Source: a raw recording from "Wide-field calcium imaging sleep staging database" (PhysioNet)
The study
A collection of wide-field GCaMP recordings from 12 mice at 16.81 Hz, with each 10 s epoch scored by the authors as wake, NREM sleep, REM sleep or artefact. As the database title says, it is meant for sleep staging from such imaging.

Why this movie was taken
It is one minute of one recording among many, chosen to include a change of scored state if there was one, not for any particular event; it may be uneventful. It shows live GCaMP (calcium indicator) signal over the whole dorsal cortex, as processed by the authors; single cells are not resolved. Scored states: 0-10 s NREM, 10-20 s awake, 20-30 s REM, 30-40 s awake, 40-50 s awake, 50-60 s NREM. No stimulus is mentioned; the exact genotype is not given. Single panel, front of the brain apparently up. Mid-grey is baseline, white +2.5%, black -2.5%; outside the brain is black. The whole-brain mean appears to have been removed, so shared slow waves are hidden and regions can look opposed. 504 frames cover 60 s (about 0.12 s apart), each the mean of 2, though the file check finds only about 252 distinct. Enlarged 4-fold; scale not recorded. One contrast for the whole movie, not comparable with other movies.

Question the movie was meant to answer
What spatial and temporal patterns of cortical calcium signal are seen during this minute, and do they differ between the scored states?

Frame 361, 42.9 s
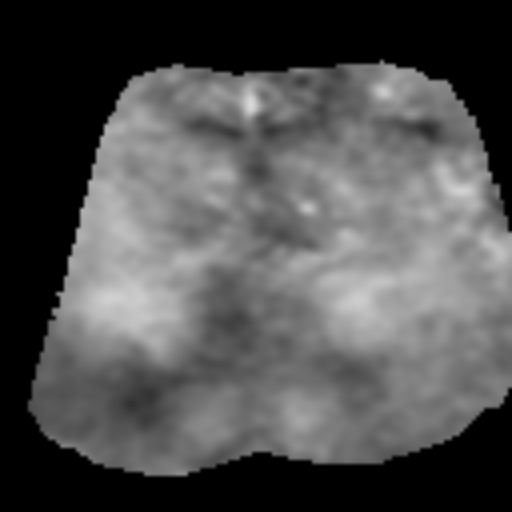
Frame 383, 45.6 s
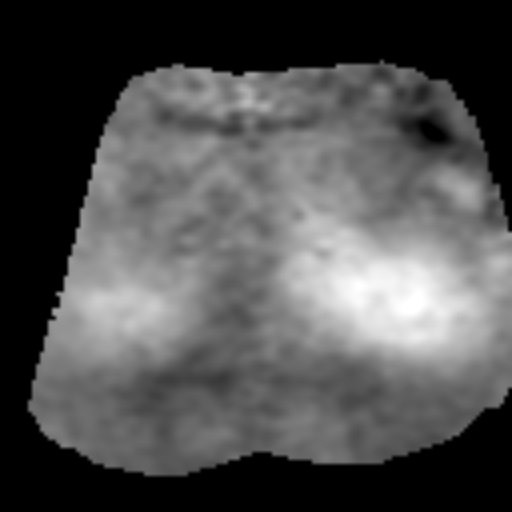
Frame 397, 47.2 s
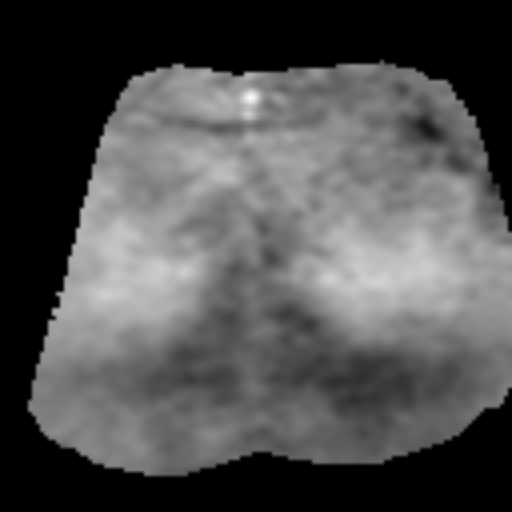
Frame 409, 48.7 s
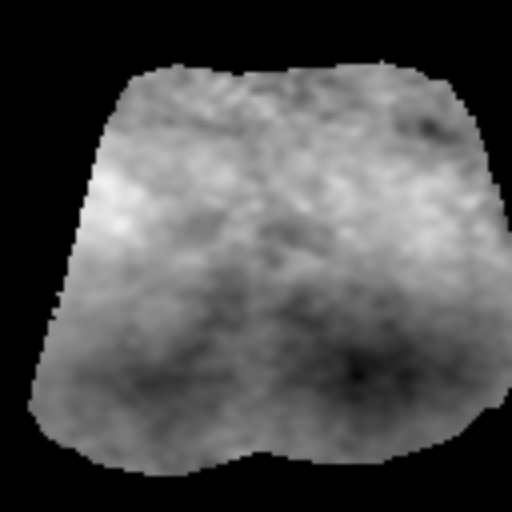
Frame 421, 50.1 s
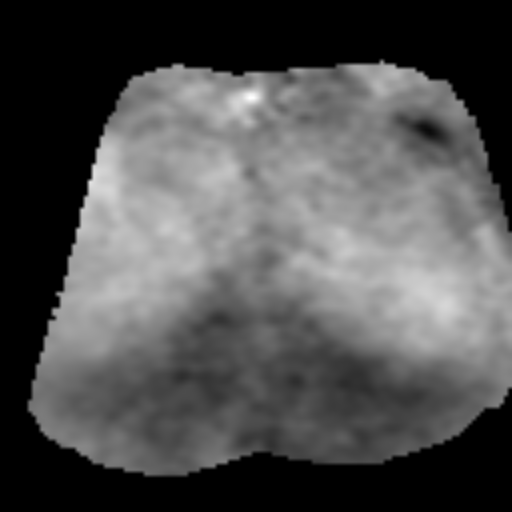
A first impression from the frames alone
A one-sided somatosensory surge is followed about a second later by a deeper low just behind it on the same side. Frames: one somatosensory cortex surges far above its partner (about 44.7-46.0 s). As it fades, a low develops directly posterior from about 46.6 s and is deepest on the surging side near 48.7 s. The notes describe both events but do not link them. Inference: intense local firing may recruit inhibition or push neighbouring cortex into a down state, resembling a local K-complex-like event or local sleep pressure just before scored NREM. Alternatively, the delayed low may be uncorrected absorption from blood flow evoked by the surge, which would be expected roughly a second or two later. Either reading is informative, and one event cannot separate them.

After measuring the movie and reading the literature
Touch-cortex surge then low: no reliable link
In one mouse a strong one-sided rise in touch-related cortex really was followed, 2-3 seconds after its peak, by a dip just behind it that was deeper on the same side, but across 30 other one-sided surges in six one-minute movies such a dip was not a reliable follower once the touch area's own swing or the filtering was taken into account.

What is against the finding comes first. Across 31 one-sided somatosensory surges in six movies of three mice, posterior asymmetry 1.4-3.5 s later averaged -0.19 z (p=0.13); 17 of 31 were negative, and only 2 of 31, this one included, were as low as this event. An added low of 0.5 SD was found by the same test.

The sequence itself is real, as a single event. Right somatosensory cortex rises to +2.1% at 45.5 s while the left stays near +0.8 to 1.0%. Cortex behind it darkens from about 46.5 s and reaches -1.8% at 48.7 s, the left partner -1.0%. The right excess cannot come from removing a whole-brain mean, and the image does not move. But the low is mostly bilateral, and its right-sided part advances from the back of the brain (47.0 s) to parietal rows (48.1 s) and the former surge site (about 49 s), in 4 of 4 column sets. An earlier, less one-sided hump at 43.5 s had no such low after it.

My first explanation, entry into an NREM map, failed its test. The later map is absent from this movie's first NREM epoch (correlation 0.04) and from most NREM of two other movies of the mouse, yet as strong as 0.68 in one wake and one REM epoch; 0 of 2 other wake-to-NREM changes show a clear posterior low. The cause of the bilateral change is untested and may be slow drift.

Some measurements favour the first reader. Large surges behave differently: 8 of 10 others above 2 SD are followed by a posterior low when slow signal is filtered out (p=0.014). Without that filter it is 4 of 10 (p=0.62). In those events the posterior strip rises with the somatosensory area (+2 z) and both swing back, the latter further; with the shared part removed, nothing remains in 30 other surges (p=0.51) or the 10 large ones (p=0.27). The main movie's lag coefficient remains negative without the event (-0.31), though it is positive in 5 of 5 other movies. The size trend is r=-0.33 without the event (p=0.08).

The best reading is a broad one-sided fluctuation swinging back, coinciding with a slow bilateral change (about 65%). Inhibition or a local down state is untested: no field potential. Blood absorption has the right delay but the wrong place, and cannot be excluded without haemoglobin maps.

The nearest paper opened, PMC5648115, shows front-back opposition in mouse calcium maps under anaesthesia. Only the one-sided order in one event is left as new, with no supported link.

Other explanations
Rebound, inhibition or local down state caused by the surge: about 15%. FOR: order and side; size trend r=-0.41 over 31, -0.33 without this event (p=0.08); 8 of 10 other large surges with the high-pass; main partial coefficient -0.35. AGAINST: unfiltered 4 of 10; nothing beyond SS's own reversal; partial coefficient positive in 5 of 5 other movies; low advances towards the surge site in this event.
Uncorrected blood absorption: about 8%. FOR: 1-3 s delay is right, and SS's own reversal after large surges (9 of 10 high-passed, 8 of 10 detrended) could be partly this. AGAINST for the posterior low: R-L low is -0.37 in surge-core rows (surge +1.35) and -1.23 in rows 82-90 (surge +0.67); the two maps correlate at +0.47, not negatively. No haemoglobin data.
Entry into an NREM map: about 7%, see above; only FOR is correlation rising from 0.24 (45 s) to 0.84 (48 s) before scored NREM, which slow drift or baseline processing would also give.
Motion or mean removal making the right excess: under 5%.

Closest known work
PMC5648115 (passages opened; Washington University), the nearest: GCaMP6 imaging corrected for haemoglobin with global-signal regression; under ketamine/xylazine, delta calcium is anti-correlated between anterior and posterior cortex. Same: front-back opposition with mean regression. Differs: anaesthesia, lags up to 0.06 s, group maps; no one-sided surge then low in the passages read. Left as new: only the one-sided order in a single event, without a supported link.
PMC5401891 (passages opened): voltage slow-wave motifs from somatosensory to visual and from visual to motor cortex. Differs: barbiturate, depolarising waves.
PMC9653484 (passages opened): cortex-wide GCaMP in sleeping mice with global signal removal; somatosensory cortex more active in NREM, mainly symmetric components. Differs: no such sequence in the passages read.
PMC12119086 (passages opened): haemodynamic occlusion seen with GFP, variable across regions; keeps the blood rival open.
PMC5444901 (abstract only): interneurons control up and down transitions.

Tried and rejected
My own NREM-map explanation: tested in 4 movies of Ms10 and rejected as state-specific. Mean removal as cause of the right excess: it cancels in R-L. Surge-triggered average: null over 31, added-signal control works. Nine ROI placements: -0.24 to +0.06 z, p 0.062 to 0.68, lateral ones the most negative. Large surges: depends on filter. Reverse trigger against chance: 5 of 9 against 29%, 11 of 32 against 36%; nine lows are too few to judge. State: wake 17 surges -0.23, NREM 13 -0.17, REM 1 +0.39. Anterior control region: no low (+0.24). Motion: none.
Could processing or excerpting make it? The 2-frame averaging is too short for a 2-3 s event; mean removal can make the bilateral front-back opposition but not the R-L excess. My 0.04 Hz high-pass can create or deepen undershoots, and the large-surge effect depends on it. Authors' own filtering is unknown. One minute per movie makes slow drift look like a state change. Limits: 3 mice; ROIs use one coordinate set with fitted midline; p values uncorrected.

